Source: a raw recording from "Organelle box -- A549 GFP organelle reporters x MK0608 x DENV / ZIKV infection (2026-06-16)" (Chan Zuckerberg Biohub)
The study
Live human lung A549 cells carrying one GFP organelle marker and one mCherry virus reporter are imaged with or without dengue or Zika virus, and with either MK-0608 (an inhibitor of viral genome replication) or its solvent DMSO.

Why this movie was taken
It is one of 16 fields of well D6 (Zika virus plus 30 uM MK-0608) in a systematic collection; it was not chosen for what it shows. Comparison wells are Zika with DMSO and uninfected with either treatment. Top left: GFP-G3BP1, a stress granule marker (maximum projection, perhaps not the cells' whole depth). Top right: label-free phase, one plane. Bottom left: mCherry pAL17, a ZIKV translocation sensor; from general knowledge, such sensors are anchored in the endoplasmic reticulum and enter the nucleus once cut by viral protease. Bottom right: merge, GFP green, mCherry magenta. Spinning-disk confocal, 0.353 µm per pixel, gamma 0.7, bright parts can saturate. Four frames, at 0, 6, 12 and 18 h after the first; filming began a few hours after virus addition, exact delay and dose not given. Cells can move, divide or detach unseen between frames. Bleaching, drift and focus are uncorrected.

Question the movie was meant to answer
In Zika-exposed cells given MK-0608, do the distributions of G3BP1 and the sensor, or the cells' appearance, change over 18 h, and if so how?

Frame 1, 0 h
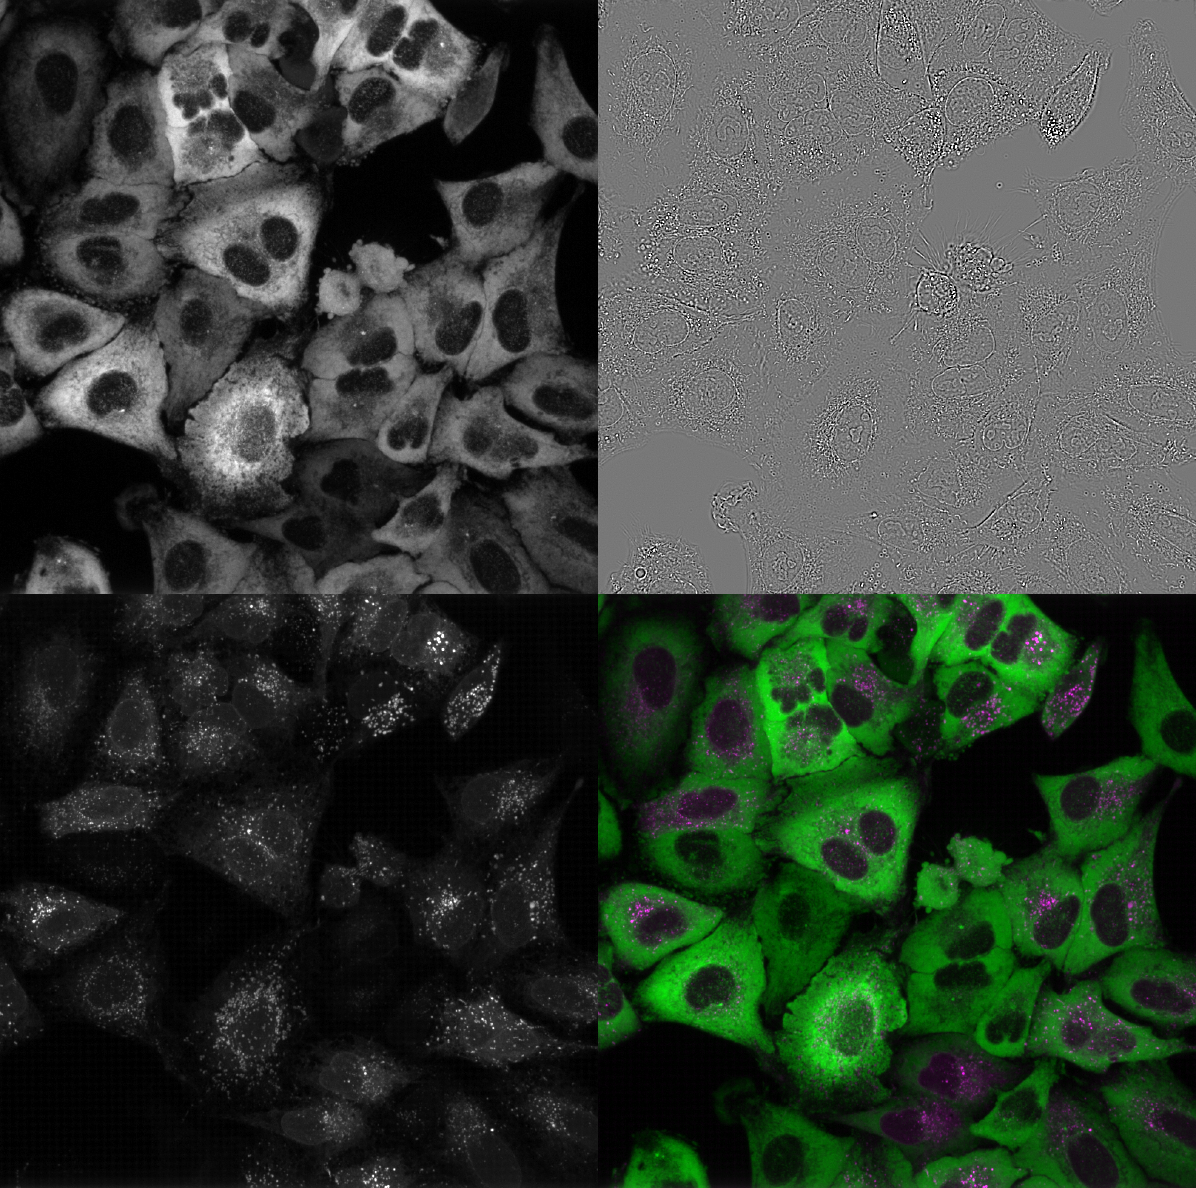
These A549 lung epithelial cells carry two reporters of different stages of an encounter with Zika virus. G3BP1 binds RNA and normally stays dispersed in the cytoplasm; when translation initiation stalls, it condenses with released mRNAs into stress granules, which flaviviruses are known to suppress in other work (about 10% of Zika-infected Huh7 cells had them at 24 h, PMC6613768). The sensor should release mCherry to the nucleus once viral NS2B-NS3 protease cuts it. MK-0608, a nucleoside inhibitor, should block genome copying, so incoming RNA might be translated but little protease should accumulate.

At this start, most cells look unstressed: G3BP1 fills the cytoplasm smoothly and is largely excluded from nuclei, with only an occasional isolated speck rather than many granules. One spread cell with a ruffled margin has coarse, patchy G3BP1 around its nucleus, which is not clearly stress granules. The sensor forms bright perinuclear puncta, probably lysosomes or aggregates holding mCherry, over a fainter cytoplasmic haze that outlines many nuclei, as an ER-anchored protein should. Faint nuclear signal is common, typically 1.7 times the nearby haze, and uninfected cells show the same, so it is baseline rather than cleavage. The layer is mostly flat and attached, with some binucleate or lobed-nucleus cells. Two adjoining rounded, blebbing cells on retraction fibres are either daughters finishing division or dying cells; similar pairs occur in an uninfected well. Nothing here identifies which cells are infected.

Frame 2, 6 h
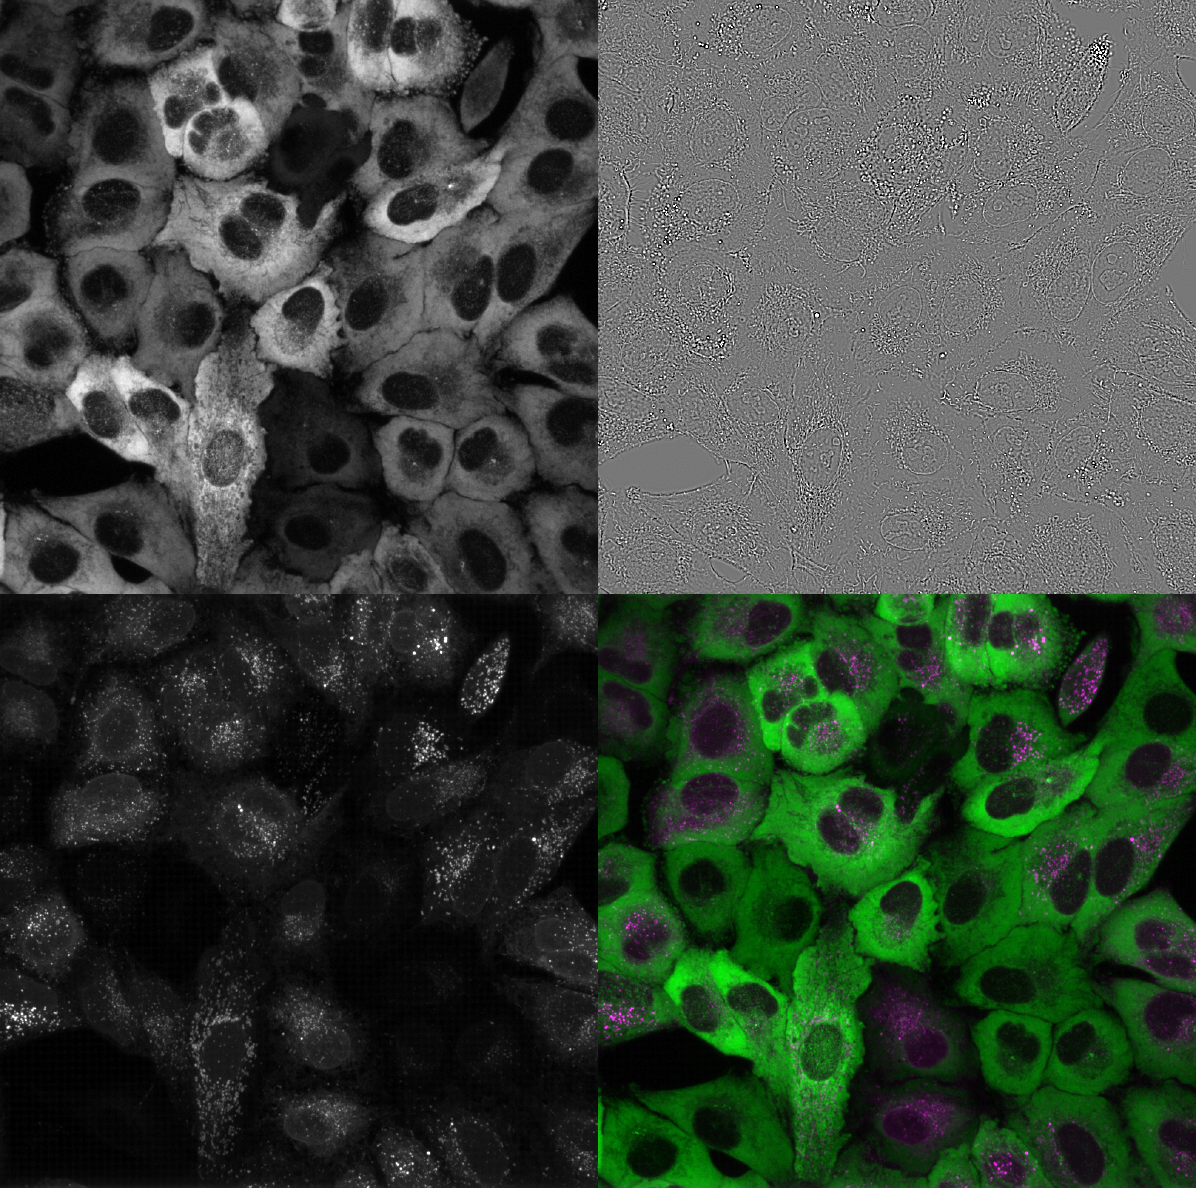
The layer is behaving like healthy, migrating epithelium. Over 6 h the cells spread and rearranged until they covered most of the bare ground (about 78% to 89% of the field), including the large upper gap, where a very low-G3BP1 cell now lies flat. Division probably helps: where one bright mononucleate cell bordered the lower gap, a matched pair of equally bright cells now stands. G3BP1 stays diffuse and mostly outside nuclei, with isolated specks but no widespread granules, so there is no sign of a broad translation-stalling stress response. The coarse-patterned cell went from broad and ruffled to long and narrow without its patches condensing into clear granules.

The sensor remains mainly in perinuclear puncta and a faint cytoplasmic haze. Nuclear signal is still at baseline, about 1.4 times the haze, including in what are probably the same two low-G3BP1 neighbours. That fits little protease under MK-0608, but also few infected cells or too early a time: Zika-exposed cells without the drug have hardly changed by now either.

The two blebbing cells are gone from their place, now occupied by flat cells; they may have re-spread as daughters or detached.

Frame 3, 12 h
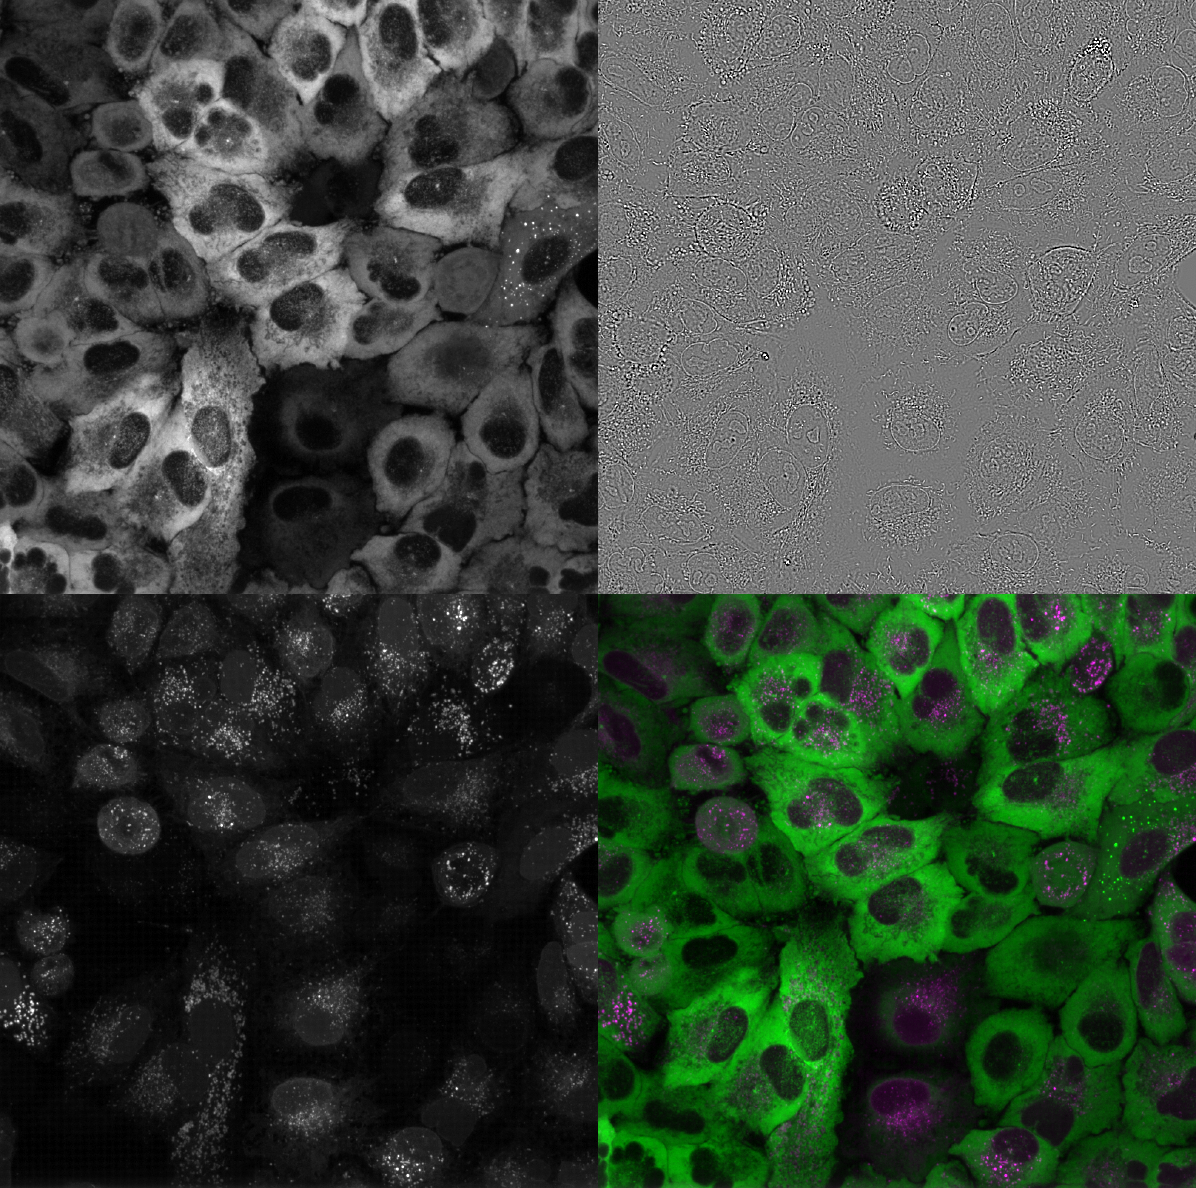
The sensor has begun moving into nuclei. Several cells across the layer now hold smooth mCherry throughout an evenly filled nucleus, still modestly: the typical nucleus is about twice its nearby cytoplasm, against 1.4 at 6 h. Uninfected cells with or without MK-0608 show no such rise, so early viral protease activity is the likeliest cause. The shift is weaker than in Zika-exposed cells given only solvent, where the ratio is already about 3 to 4. Other cells, including the coarse-G3BP1 cell, show no gain.

One cell has also put G3BP1 into some forty bright, discrete cytoplasmic foci, the first convincing stress granule pattern here. Its nucleus is evenly filled with sensor, about twice its cytoplasm, so it may well be infected, and viral RNA sensing through PKR could be the trigger. Translation may have stalled in it, though Zika in other work activated PKR without arresting translation (PMC10653888). Smooth-looking cells held that area at 6 h, and nearly all its neighbours keep G3BP1 diffuse, so this is a single-cell response.

The layer is otherwise still growing: cells have closed the lower-left gap and packed more tightly. Two round cells have G3BP1 throughout with no dark nucleus, and sensor puncta scattered or ringed; they are probably in mitosis, where nuclear envelope breakdown mixes the compartments. Their cell-wide sensor haze therefore isn't evidence of cleavage. Small paired cells nearby may be recent daughters.

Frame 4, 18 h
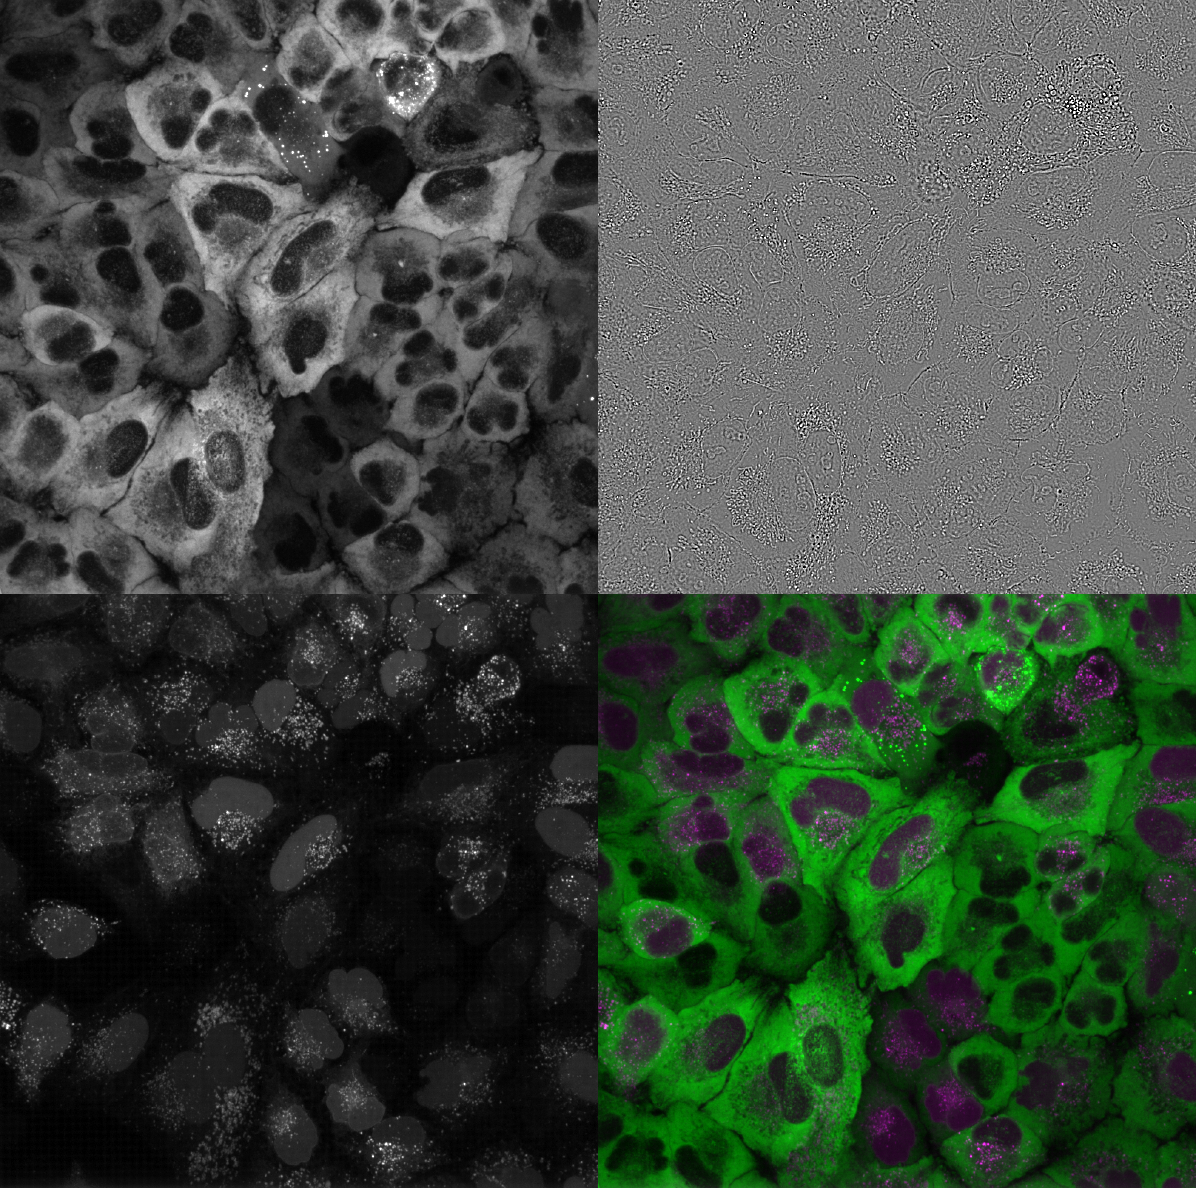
The sensor's move into the nucleus, modest at 12 h, has strengthened. Smooth mCherry now fills whole nuclei across the layer, about 2.4 times the nearby cytoplasm, most strikingly in the tall high-G3BP1 cells at its centre, while perinuclear puncta remain. Viral protease cutting the sensor would do this, implying some Zika translation or replication despite MK-0608. Uninfected cells with either treatment stay near 1.3, which argues against leakage, rising expression or a drug effect alone. Zika-exposed cells without the drug reach 5 to 8, so MK-0608 probably slows the infection rather than stopping it. The response is uneven: the coarse-G3BP1 cell's nucleus is no brighter than at the start.

Several nuclei are kidney-shaped around a juxtanuclear zone where sensor puncta cluster. Zika replication vesicles gather on one side of the nucleus in A549 cells in other work (PMC13288479), but lobed and kidney-shaped nuclei are equally ordinary in uninfected wells here, so this shape doesn't mark infection.

G3BP1 stays mostly diffuse. The 12 h granule-bearing cell cannot be followed with confidence; a cell near its place has a sensor-filled nucleus but diffuse G3BP1, so its foci may have dissolved. Another cell has about forty scattered foci, and a rounded neighbour has dense ones. Both have strongly sensor-filled nuclei, which ties the stress to probable infection, though it remains sporadic. Four low-G3BP1 cells replace two, probably by division, and the layer is nearly closed.

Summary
These A549 cells report two steps of a Zika encounter. G3BP1 condenses into granules when translation stalls, and the sensor should send mCherry into the nucleus once viral protease cuts it. MK-0608 should limit genome copying, and so protease.

From 0 to 6 h the cells spread over bare ground with G3BP1 diffuse and the sensor in perinuclear puncta and faint haze, its nuclear signal no higher than in uninfected cells. At 12 h smooth mCherry began to fill nuclei in several cells, one of which held some forty G3BP1 foci; two round cells, probably in mitosis, had reporters mixed throughout. At 18 h the nuclear signal was stronger while puncta remained, and two cells, both with sensor-filled nuclei, had many G3BP1 foci. Viral cleavage is the likeliest cause of the sensor's move.

The layer kept crowding and nearly closed, and four low-G3BP1 cells stood where two had been. Growth continued without widespread cell loss, although individual deaths could be missed.

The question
Largely answered: yes, the distributions change. The typical ratio of nuclear to nearby cytoplasmic sensor was 1.7, 1.4, 2.0 and 2.4 at 0, 6, 12 and 18 h, so the shift began between 6 and 12 h. Cells dim in the sensor are uninformative. G3BP1 stayed diffuse in nearly all cells, with granules in one cell at 12 h and two clear ones at 18 h. Cells became more numerous and packed; nuclear shape gave no infection-linked change.

The comparison fields suggest why. Uninfected cells, with MK-0608 or DMSO, stayed at 1.3 to 1.5 at 12 and 18 h and had no granule-filled cells, so leakage, rising expression or the drug alone are unlikely explanations. Zika with DMSO reached about 3 to 4 at 12 h and 5 to 8 at 18 h, with granules in many cells. A second drug-treated field reached 3.9 at 18 h. MK-0608 therefore seems to delay and weaken the response without abolishing it; in Vero cells the same compound nearly blocked Zika antigen at 11 µM (PMC4862633). This rests on one well per condition and few fields, and a viral RNA or antigen stain is still needed to measure infection itself.

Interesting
1. Stress granules fill single cells among diffuse neighbours, and each of these cells has a sensor-filled nucleus. Granules are common in Zika with DMSO and absent from the uninfected fields, so infection is the likely trigger, perhaps viral RNA sensing. I am fairly confident of the link but not of the pathway, and bodies formed by RNase L activity could look similar. Test with TIA1, phospho-eIF2α and viral RNA staining, PKR and RNase L knockouts, cycloheximide, and filming every 10 minutes.

2. The sensor response is uneven. Some nuclei fill strongly, while the coarse-G3BP1 cell's nucleus is as dim at 18 h as at 0 h, assuming it is the same cell. It may be uninfected, better protected by the drug, or slower. I am confident of the unevenness but not of its reason. Single-cell tracking with an end-point viral RNA stain would separate these.

3. The coarse-G3BP1 cell keeps a speckled G3BP1 signal over its nucleus at all four times, while most neighbours exclude it. G3BP1 may be entering the nucleus, or overlying cytoplasm may be projected onto it. I am confident of the pattern, assuming it is the same cell, but unsure of its location. Optical sections with a nuclear envelope marker would decide.

